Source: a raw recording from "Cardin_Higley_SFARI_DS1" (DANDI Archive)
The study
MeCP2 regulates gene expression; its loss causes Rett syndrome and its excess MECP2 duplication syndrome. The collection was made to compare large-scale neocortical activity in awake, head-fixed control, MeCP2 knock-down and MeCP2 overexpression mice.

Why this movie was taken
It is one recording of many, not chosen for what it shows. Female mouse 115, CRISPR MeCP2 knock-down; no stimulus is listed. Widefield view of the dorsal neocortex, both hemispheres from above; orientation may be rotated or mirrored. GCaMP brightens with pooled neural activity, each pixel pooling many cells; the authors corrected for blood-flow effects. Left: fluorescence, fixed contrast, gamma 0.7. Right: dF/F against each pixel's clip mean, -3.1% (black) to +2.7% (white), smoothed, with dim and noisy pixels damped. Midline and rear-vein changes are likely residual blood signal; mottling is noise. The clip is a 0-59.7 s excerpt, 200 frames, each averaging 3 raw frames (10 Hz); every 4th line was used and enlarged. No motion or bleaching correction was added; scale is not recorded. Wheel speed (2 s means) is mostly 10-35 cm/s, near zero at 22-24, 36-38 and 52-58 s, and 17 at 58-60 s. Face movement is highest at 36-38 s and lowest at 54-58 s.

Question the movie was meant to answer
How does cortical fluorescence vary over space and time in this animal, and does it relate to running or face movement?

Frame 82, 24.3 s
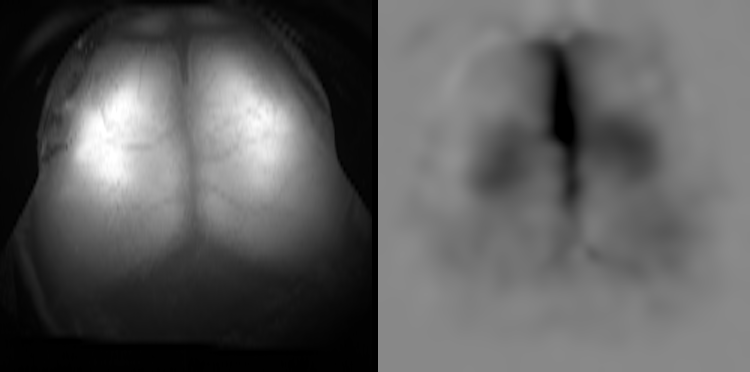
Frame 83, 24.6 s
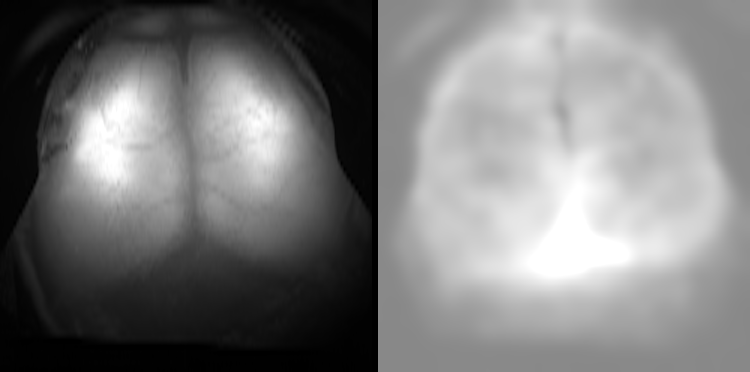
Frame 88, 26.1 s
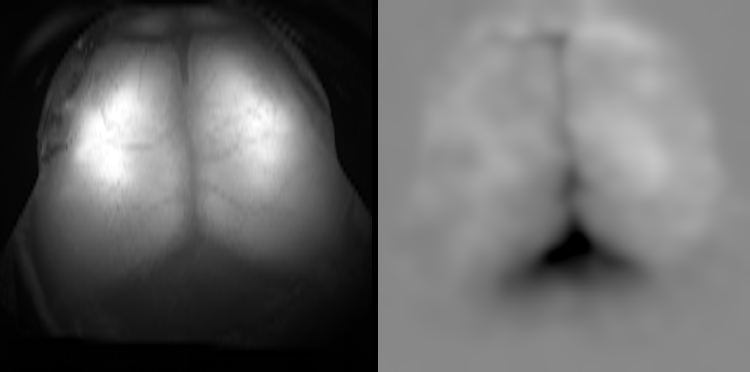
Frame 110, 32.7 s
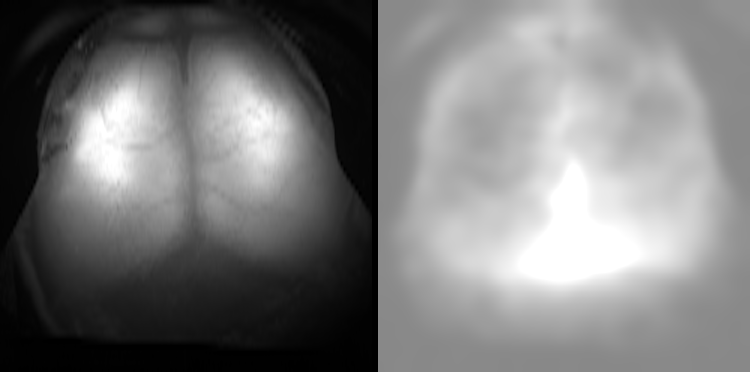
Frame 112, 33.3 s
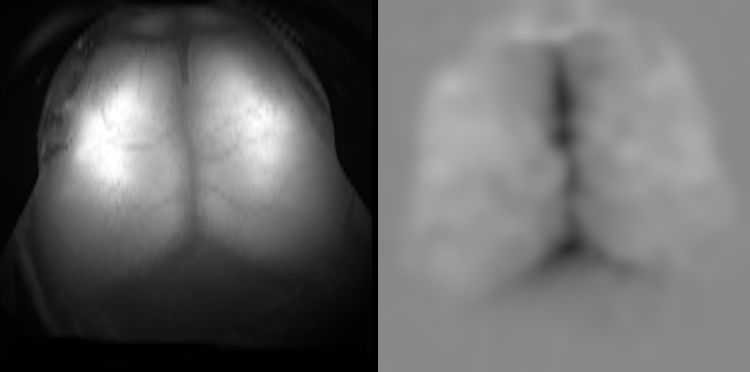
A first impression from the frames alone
A stop-and-restart-like cortical sequence appears while the wheel bin lists running. Seen: from 31.8 to 32.4 s the mid-cortical pair dims selectively and the anterior sinus is dark. At 32.7 s, within one frame, cortex, hemisphere rims and confluence all brighten. The listed restart shows the same order (pair and anterior sinus dark at 24.3 s, flash with saturated confluence at 24.6 s). The end of the long pause gives a weaker version (58.5 to 58.8 s). Here the 2 s wheel averages are 22-24 cm/s. Inference: either a sub-second pause or missed stride is hidden by the averaging, or cortex and veins can run the whole transition sequence without a locomotor stop. The second would mean the sequence follows an internal state or posture rather than wheel motion.

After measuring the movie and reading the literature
Brief stillness-like brain pattern within a listed run
Once in this minute, for about a second while a mouse was listed as running, its brain surface took on the dim limb-area pattern of its long standstills and then brightened; a pause hidden by two-second averaging is the likeliest cause, but the data cannot show it.

The test that would settle this, wheel and face traces at full rate, could not be run, and the cause is therefore open.

At the long standstills of this mouse, 22-24 and 52-58 s, a pair of mid-cortical territories, where limb sensorimotor cortex is expected, goes dark relative to the rest of dorsal cortex, and the surface brightens when running resumes. The reader saw the same order near 32 s, when the 2 s wheel means are 22 and 24 cm/s. That is one event in one mouse, and it is in the pixels. Pair contrast falls from +0.23 to -0.86 between 31.2 and 32.1 s, then the surround rises by 2.10, second only to the listed restart. Frames 107 and 108 are the only 2 of 133 interior running frames whose map matches an independent stop above 0.8; the best, 0.94, equals ordinary stop frames. Motion, light change and repeated frames are excluded.

Some tests went against it. The depth alone could arise from a slow fluctuating signal (p 0.065). The five-frame template does not beat phase-shuffled data in strength, and a whole-clip lagged vein fit absorbs much of the dip. A vein fit from running frames does not. By the map test no other running movie repeats it, 0 of 4, though that search is weak.

A brief general stillness hidden by averaging is the likeliest cause, about 0.5. Face movement is the lowest of 24 running bins, and the wheel means leave room for 1.2-1.4 s of full stop. But slowing is not sufficient here: 0 of 9 slow bins show the pattern, and at 36-38 s, with the wheel at 3 cm/s and the face most active, the pair is bright. Pair contrast follows face movement (r 0.84) more than wheel speed (0.43) in this movie. So the reader's second reading, that the sequence follows state or posture, keeps 0.2.

The projection cannot produce a four-frame dip, but the 2 s wheel averaging could create the mismatch, and a 60 s excerpt gives no rate.

Nearest opened paper is PMC10120783, which reports averaged somatosensory activation in walking and widespread activation at starts. Running-onset vein constriction and activity-independent brightening (PMC11931294, PMC12119086) may supply part of the flash. No source paper is linked. What is left is a single case, and a reason to check fine wheel traces before calling a 2 s bin 'running'.

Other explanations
1. Internal state or posture change with running unbroken (0.2). For: pair contrast follows face movement more than wheel; flashes occur with the wheel at 0 in mice 104 and 115. Against: no other in-run case in 133 running frames; face and wheel means both fall here.
2. Slowing or missed stride without a stop (0.18). For: dip gain is 0.64 of the stop pattern, bin means stay above 20. Against: 0 of 9 slow bins show the pattern; a short full stop would also fall short of plateau.
3. Chance fluctuation of a slow signal (0.06). For: AR(1) p 0.065 for depth, failed strength test. Against: map match of 0.94 and the flash that follows.
4. Vascular residue producing the pair dip (0.05). For: whole-clip lagged vein fit absorbs much of it. Against: no zero-lag vein relation in running frames, R2 0.04; 6 dark-sinus frames go the other way. For the flash, a vascular share is likely.
5. Motion, light, splice or display artefact (0.01). Against: checks.

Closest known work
Nearest: PMC10120783 (opened), widefield GCaMP6f in spontaneous and motorised walking. Same: widespread activation at start; primary somatosensory nodes most raised over rest in steady walk. Differs: averages over start, walk, stop and post-stop periods, slower mice (about 7 cm/s), anterior M2 raised at spontaneous stops; no single brief pause in the passages read. Left as new: one single-event case, about 1 s long, inside a bin listed as running.
PMC12119086 (opened): activity-independent GFP brightens about 1% at locomotion onset, attributed to vasoconstriction. Same: an onset flash can be vascular. Differs: mainly two-photon in V1 and ACC, no calcium sensor.
PMC11931294 (opened): total haemoglobin in large draining veins falls at locomotion onset. Same: fast vein change at running onset. Differs: no calcium, no pauses.
PMC10238096 (search abstract only): cholinergic and noradrenergic axons track whisking and locomotion; different signal.
PMC5383702 (search abstract only): M1 and V1 population calcium in freely moving mice; no map.

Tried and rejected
Full-rate behaviour traces and whole session: not available.
Brain motion, off-brain light and repeated frames: absent. First motion script failed on a library argument and was replaced.
Five-frame template with phase shuffling: fails in strength, ambiguous in shape.
Depth alone as evidence: dropped after the AR(1) null gave p 0.065.
Whole-clip lagged vein regression absorbs much of the dip; running-only fit does not.
Confluence brightening as a restart mark: not specific.
'The pattern appears at every near-stop': rejected; it is absent at 36-38 s, wheel 3 cm/s.
Mouse 114 at 57 s as a repeat: rejected, cortex-wide and no map match.
Knock-down-specific effect: not supported; the ordinary pattern is also in both controls.
Display and averaging: 0.3 s averaging and smoothing cannot make a four-frame dip. The clip-mean baseline is shared by event and template and could raise their match, but it is common to all running frames, of which only frames 107-108 exceed 0.8. The 2 s wheel averaging could itself create the apparent mismatch.

